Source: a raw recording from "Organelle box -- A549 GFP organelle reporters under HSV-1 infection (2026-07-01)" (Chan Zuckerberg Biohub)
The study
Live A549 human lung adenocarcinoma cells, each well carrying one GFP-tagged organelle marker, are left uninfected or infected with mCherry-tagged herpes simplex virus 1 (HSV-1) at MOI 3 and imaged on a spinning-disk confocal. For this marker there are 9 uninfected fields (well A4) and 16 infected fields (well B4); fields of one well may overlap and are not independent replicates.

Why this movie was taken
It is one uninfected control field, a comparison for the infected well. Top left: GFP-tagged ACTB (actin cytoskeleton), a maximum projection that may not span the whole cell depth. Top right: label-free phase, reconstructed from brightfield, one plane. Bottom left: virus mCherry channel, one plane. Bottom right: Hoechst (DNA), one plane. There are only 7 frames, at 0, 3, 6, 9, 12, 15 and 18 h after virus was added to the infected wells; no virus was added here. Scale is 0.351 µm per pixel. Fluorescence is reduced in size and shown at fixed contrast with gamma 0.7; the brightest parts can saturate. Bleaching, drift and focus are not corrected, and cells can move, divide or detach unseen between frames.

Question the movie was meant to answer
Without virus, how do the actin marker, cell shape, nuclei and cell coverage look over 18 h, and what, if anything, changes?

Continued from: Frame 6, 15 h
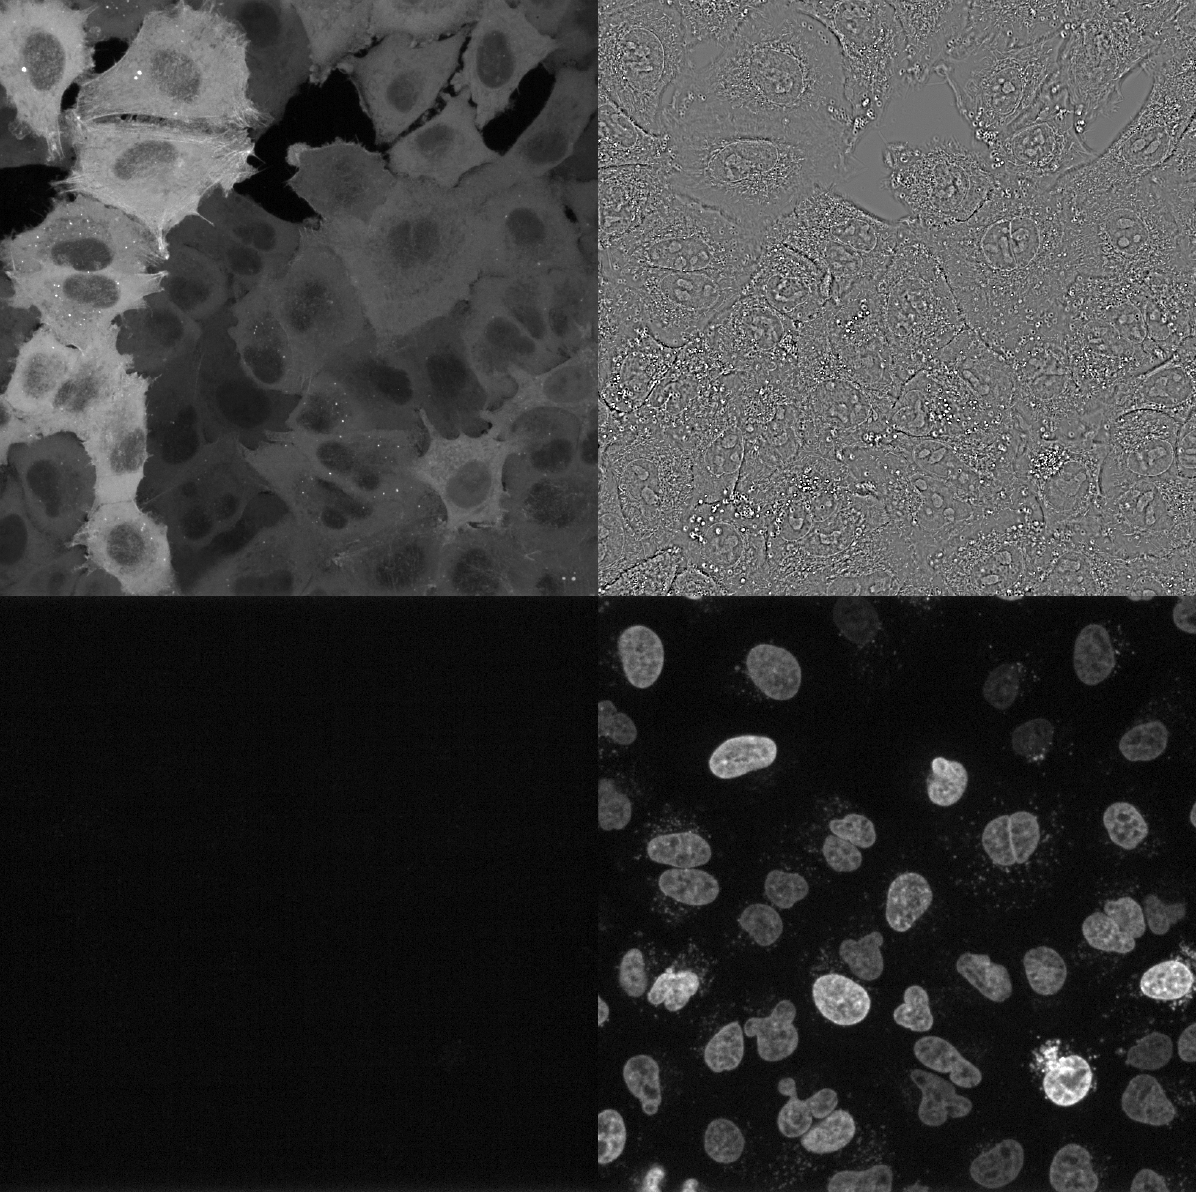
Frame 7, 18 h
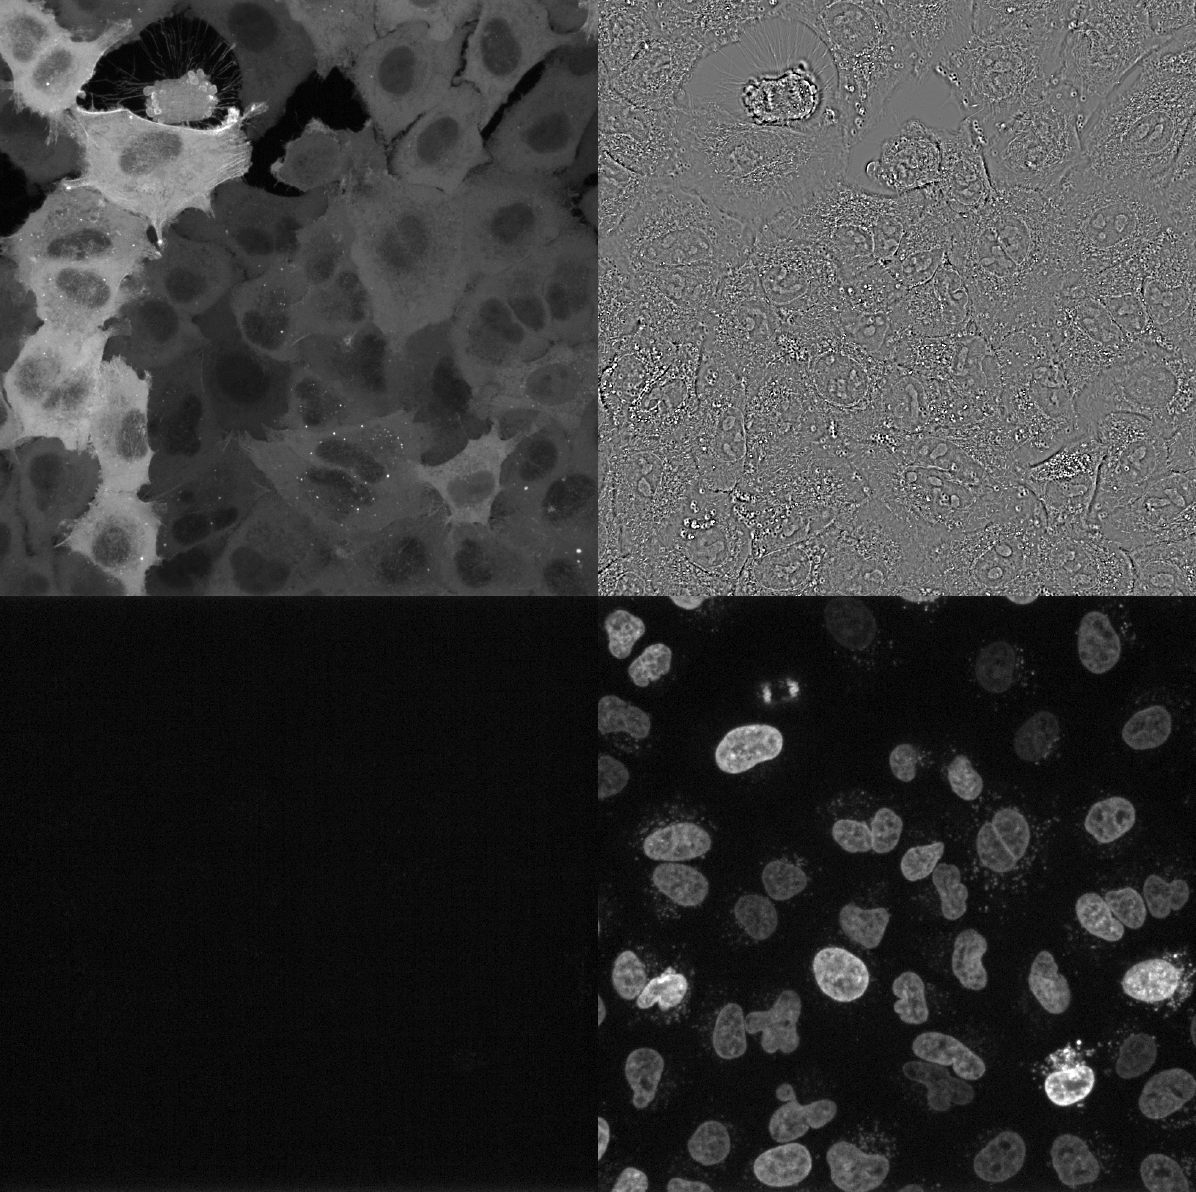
The uninfected cells are still dividing at 18 h, and one mitosis explains the largest new gap. The broad, GFP-rich upper-left cell has rounded into anaphase: two parallel chromosome plates have separated, retraction fibres span the bared substrate, and knobbly cortical bumps at its ends are probably polar blebs, which are thought to relieve pressure imbalance in other dividing cells (PMC8065111). Along the edge this retreat exposed, the neighbour below now carries a smooth, bright actin rim that was not resolved at 15 h, suggesting a contractile bundle formed or tightened there. Total coverage has levelled off, at about 96% in GFP and 99% in phase.

Two smaller nuclei have replaced one in the far upper-left cell, the cell beside the upper central gap and the central cell, so each probably divided. The central cell's smooth nucleus gave one smooth and one lobed successor, so lobing can arise anew as well as resolve. The flattened pair has rotated as a unit, further favouring a binucleate cell.

The granular cell is smaller again but attached, its mCherry smudge no stronger. The uninfected baseline is thus rising confluence, transient mitotic gaps, uneven actin signal and irregular nuclei, without detectable viral signal.

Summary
Uninfected A549 cells build an epithelial sheet by coupling actin-driven spreading to division. At 0 h the sheet had wide gaps. Its edge cells carried ruffles and protrusions, and its concave edges bore bright actin rims, probably contractile bundles. By 3 h the small internal hole had closed. By 6 h bright cells had fanned out and divided the remaining space, and by 15 h the lower-left hole was filled.

Meanwhile cells kept dividing. Metaphase at 0 h, metaphase and furrowing at 9 h and anaphase at 18 h were caught directly. Paired condensed chromatin at 6 and 15 h, at the field edge, marks two probable late mitoses, and other divisions are inferred from paired successors. Nuclei rose from about 37 to about 57, although migration across the field edge may contribute. Mitotic rounding repeatedly bared substrate crossed by retraction fibres. The 9 h cell's daughters covered theirs by 12 h. Confluence therefore rose with brief local reversals, and free-edge ruffles became fewer as contacts replaced open margins.

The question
This movie answers it clearly for one field, but only partly for the population. Without virus, coverage rises from about 69 to 96% in GFP, and 77 to 99% in phase, which also sees GFP-poor cells. Almost all of this comes by 15 h; mitotic gaps at 9 and 18 h are local. Two other fields of this well also fill in. GFP-ACTB remains uneven between cells, concentrated at some edges and lower over interphase nuclei. Cells generally stay flat except in mitosis. Nuclei divide, and lobed or budded forms are present from 0 h. No viral mCherry appears: faint puncta over granular cytoplasm exist from 0 h and do not build up. In one infected field of another well, by contrast, most cells retracted or rounded by 9 h and mCherry filled many by 12 h. Rounding, retraction fibres and irregular nuclei alone therefore cannot be taken as HSV-1 effects. Hoechst dims through the series, which is not interpretable given possible bleaching, focus and dye loss; typical GFP over covered areas stays about level. Three-hour gaps hide cell fates, and independent wells are needed.

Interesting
1. Some cells appear to carry two nuclei. The lower-central pair arose between 3 and 6 h as multilobed nuclei, which stayed together; one became smoother by 15–18 h while the other remained lobed. The flattened pair right of centre turned as a unit. Failed cytokinesis and gradual nuclear remodelling could explain the first. Confidence is moderate; a membrane marker, H2B label and five-minute imaging would test it.

2. The bright cell below the upper-left mitosis has a much stronger free-edge actin band at 18 h than at 15 h. Its neighbour's retreat may have exposed that edge and raised its tension. Confidence is low to moderate; myosin imaging, laser ablation of the band or ROCK inhibition would test it.

3. The granular lower-right cell keeps Hoechst puncta and faint mCherry-channel puncta from 0 h, and loses nearly half its area between 12 and 18 h, yet stays attached. It may be stressed, with dye held in endolysosomes, and cytoplasmic DNA is an alternative. Confidence is low; LysoTracker, a caspase reporter, an independent DNA stain and dye-free controls would distinguish these.

